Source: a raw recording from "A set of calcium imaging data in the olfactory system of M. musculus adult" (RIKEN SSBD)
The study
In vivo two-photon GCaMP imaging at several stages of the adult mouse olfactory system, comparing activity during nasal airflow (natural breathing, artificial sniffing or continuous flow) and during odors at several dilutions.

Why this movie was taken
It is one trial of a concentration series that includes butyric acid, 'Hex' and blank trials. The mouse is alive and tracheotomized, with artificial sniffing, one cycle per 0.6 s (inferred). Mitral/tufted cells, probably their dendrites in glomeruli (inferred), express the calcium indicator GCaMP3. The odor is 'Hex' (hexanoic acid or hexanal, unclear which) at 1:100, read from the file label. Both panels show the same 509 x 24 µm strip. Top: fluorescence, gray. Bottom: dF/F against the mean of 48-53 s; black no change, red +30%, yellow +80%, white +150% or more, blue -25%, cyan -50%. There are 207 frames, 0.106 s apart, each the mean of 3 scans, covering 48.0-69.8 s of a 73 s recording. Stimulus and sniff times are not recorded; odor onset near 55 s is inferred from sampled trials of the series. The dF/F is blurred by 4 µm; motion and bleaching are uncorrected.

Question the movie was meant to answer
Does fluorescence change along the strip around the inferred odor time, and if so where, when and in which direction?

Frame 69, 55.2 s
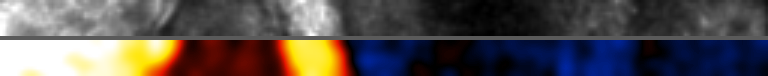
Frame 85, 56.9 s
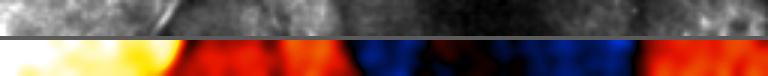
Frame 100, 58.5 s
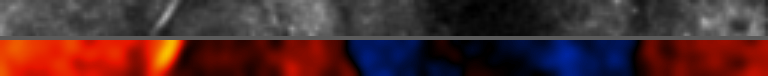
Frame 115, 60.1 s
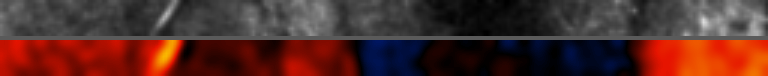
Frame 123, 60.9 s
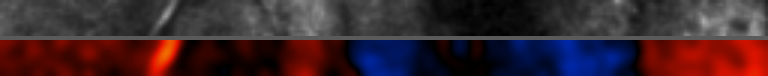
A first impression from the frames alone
A patch bordering a strongly excited band loses its sniff pulse, lies flat below baseline, then rebounds above rest with its pulse restored. Seen: from about 55.2 s the patch lies about 7-9% below baseline without its earlier 0.6 s pulse, while the band a few micrometres away reaches 80-140%. The border stays sharp and fixed. From about 61.2 s the patch recovers and overshoots to about 13-18% near 61.9-63.0 s, as the responders fall below rest. Per the notes, the silencing and rebound are absent in a blank trial. Loss of the rhythm, beyond the lower mean, suggests that sniff-driven input is gated or removed. Inference: lateral or centrifugal inhibition of the tufts, presynaptic inhibition of the axons, or odor suppression of that glomerulus's own sensory neurons. The overshoot suggests active suppression with rebound, although recovering sensory input could do the same.

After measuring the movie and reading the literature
An odor silences one spot beside excited ones
In all three trials with one odor, in one mouse, a small patch of the olfactory bulb next to a strongly excited patch fell below its resting level and nearly lost its sniff rhythm, then rose above rest when the odor ended.

The tests that would settle the mechanism (input imaging in this patch, inhibition block, repeated blanks with valve records) could not be run. What follows is one patch, one mouse and one trial per dilution.

At rest, most of this strip brightens about once per inferred sniff. In 3 of 3 Hex trials the patch before the dim stretch (A) drops below rest and nearly loses that rhythm: pulse 4.6 to 1.2, 5.4 to 0.9 and 6.0 to 1.1% (1:100, 1:900, 1:8100), mean -7.9, -10.3 and -12.7%. Afterwards it stands at +8.0, +8.2 and +3.9% with its pulse back. Three-cycle windows do not overlap between rest and odor. In the single blank, A rises 4.3% and keeps its pulse. In butyric acid it dips briefly and escapes. Border and texture hold, and patch C pulses harder in the same frames in Hex 1:100, so motion or a stopped sniff is unlikely. Averaging cannot have erased a rhythm that the same averaging preserves before, after and in C.

The second patch (B) was misread: its pulse is halved, and the blank does nearly the same (-9.5%, pulse to 58%). Only its overshoot is limited to Hex.

Mechanism is open. For loss of A's own sniff-driven input: the silenced gray level is similar in all three Hex trials, below the resting trough, and in Hex 1:100 A stays at -7.2 to -7.5% while the far-left responder falls from 145 to 15%. For lateral inhibition: in butyric acid A recovers as its neighbors decay (r -0.79 to -0.86), and across Hex trials A is deeper when the far-left responder is larger, although order is confounded. A also ends above rest after butyric acid without lasting silencing, so the overshoot need not be a rebound. I put own-input loss at 45% and inhibition at 42%.

Nearest known: PMC8059884 reports suppressed mitral/tufted glomeruli with reduced glutamate. PMC3578271 reports rebound after odor inhibition in juxtaglomerular cells; PMC11908152, exclusively suppressed glomeruli; PMC13116878, airflow-dependent resting activity that permits decreases. Left over is the combination, a near-lost airflow rhythm with overshoot in one patch over 81-fold dilution. The likely source, Iwata et al. 2017, could not be read and may show it.

So the first reader was right about A's silencing and overshoot, wrong about B in the blank, and its mechanisms remain undecided. Decisive test: image axons and mitral/tufted tufts together in A, with and without inhibition block.

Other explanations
1. Interglomerular (lateral or centrifugal) inhibition, saturated, slow or from glomeruli outside the 24 µm strip: about 42%. For: onset within a sniff of L/E excitation; recovery at 61.2-61.6 s as L falls; butyric acid time course (r = -0.79 to -0.86 with L, E and C); L of 64, 96, 119% goes with A of -7.9, -10.3, -12.7% across Hex trials (n=3; confounded with trial order and resting pulse 4.6, 5.4, 6.0). Against: A flat while L falls about 10-fold and E about 9-fold in Hex 1:100; butyric acid excites L and E to similar clipped peaks with only a 5-7% dip. Untested: inhibition block.

2. Presynaptic inhibition of A's sensory axons: about 7%. Untested. PMC7335155 cites evidence that this is largely intraglomerular; no prior rise of A is seen at 0.1 s.

3. Artefact for A (focus, bleaching, blood absorption, offset, valve flow): about 6%. Against: border and texture fixed, opposite sign in neighbors, recovery above rest, not in A in the blank (n=1). No calcium-insensitive channel exists to exclude hemodynamics. For B, the blank supports a flow or valve effect.

4. Indicator saturation hiding the pulse: rejected, A is at its low end. Scatter from bright neighbors would add signal and hide the dip (inference).

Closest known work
Nearest opened: PMC8059884 (passages read). Same: odor suppresses mitral/tufted glomerular calcium below baseline in a minority of glomeruli, nearly always with suppressed glutamate, attributed to less excitatory drive. Differs: in the passages read, no loss of an airflow pulse with overshoot across dilutions in one glomerulus beside an excited one. What is left as new is only that combination, in one patch.

PMC3578271 (passages read). Same: odor-inhibited cells fall in firing (median 88%), 4 of 7 rebound above prestimulus rate. Differs: juxtaglomerular neurons.

PMC11908152 (passages read). Same: exclusively suppressed mitral/tufted glomeruli over concentration. Differs: there more excitation drove more suppression with rising concentration; here silencing is not stronger at higher concentration.

PMC13116878 (passages read). Same: airflow-dependent resting glomerular activity that permits graded decreases. Differs: no odor loss of a sniff rhythm in the passages read.

PMC7335155 (passages read): antagonism in sensory neurons for mixtures; cites Inagaki et al. 2020 (not opened).

PMC6597857 (passages read): inhalation-linked suppression, detectable depending on resting activity; cites Economo 2016 (not opened).

PMC7378796 (passages read): sniff-locked GCaMP signals.

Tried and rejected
- Motion or focus: no matching displacement; the first registration script failed and was replaced.
- Global loss of sniff drive: rejected, C's pulse grows.
- Averaging or excerpting: each frame is the mean of 3 scans (0.106 s), well below the 0.6 s cycle, and the same averaging keeps A's pulse before and after and C's pulse during odor, so it cannot erase A's. There is no projection. The 4 µm blur adds neighbor light and would weaken the dip. The color scale clips at 150%, so L and E peaks are lower bounds. The narrow strip hides possible inhibiting glomeruli.
- Gray-panel percentages are about 1.7 times the color-panel values; gray is used only to compare floors among Hex trials. Blank gray is higher (A 0.323 against 0.20-0.21) and is not compared.
- Phase: fitted phases are unreliable because frequency was free; no claim.
- Neighbor correlations in Hex (A with E 0.59-0.71, L 0.41-0.43, C -0.50 to -0.72) cover A changes of only 1-3%, so they are weak evidence either way.
- Literature: ten searches; none returned Iwata 2017, Inagaki 2020 or Economo 2016. PMC7443284 not open.

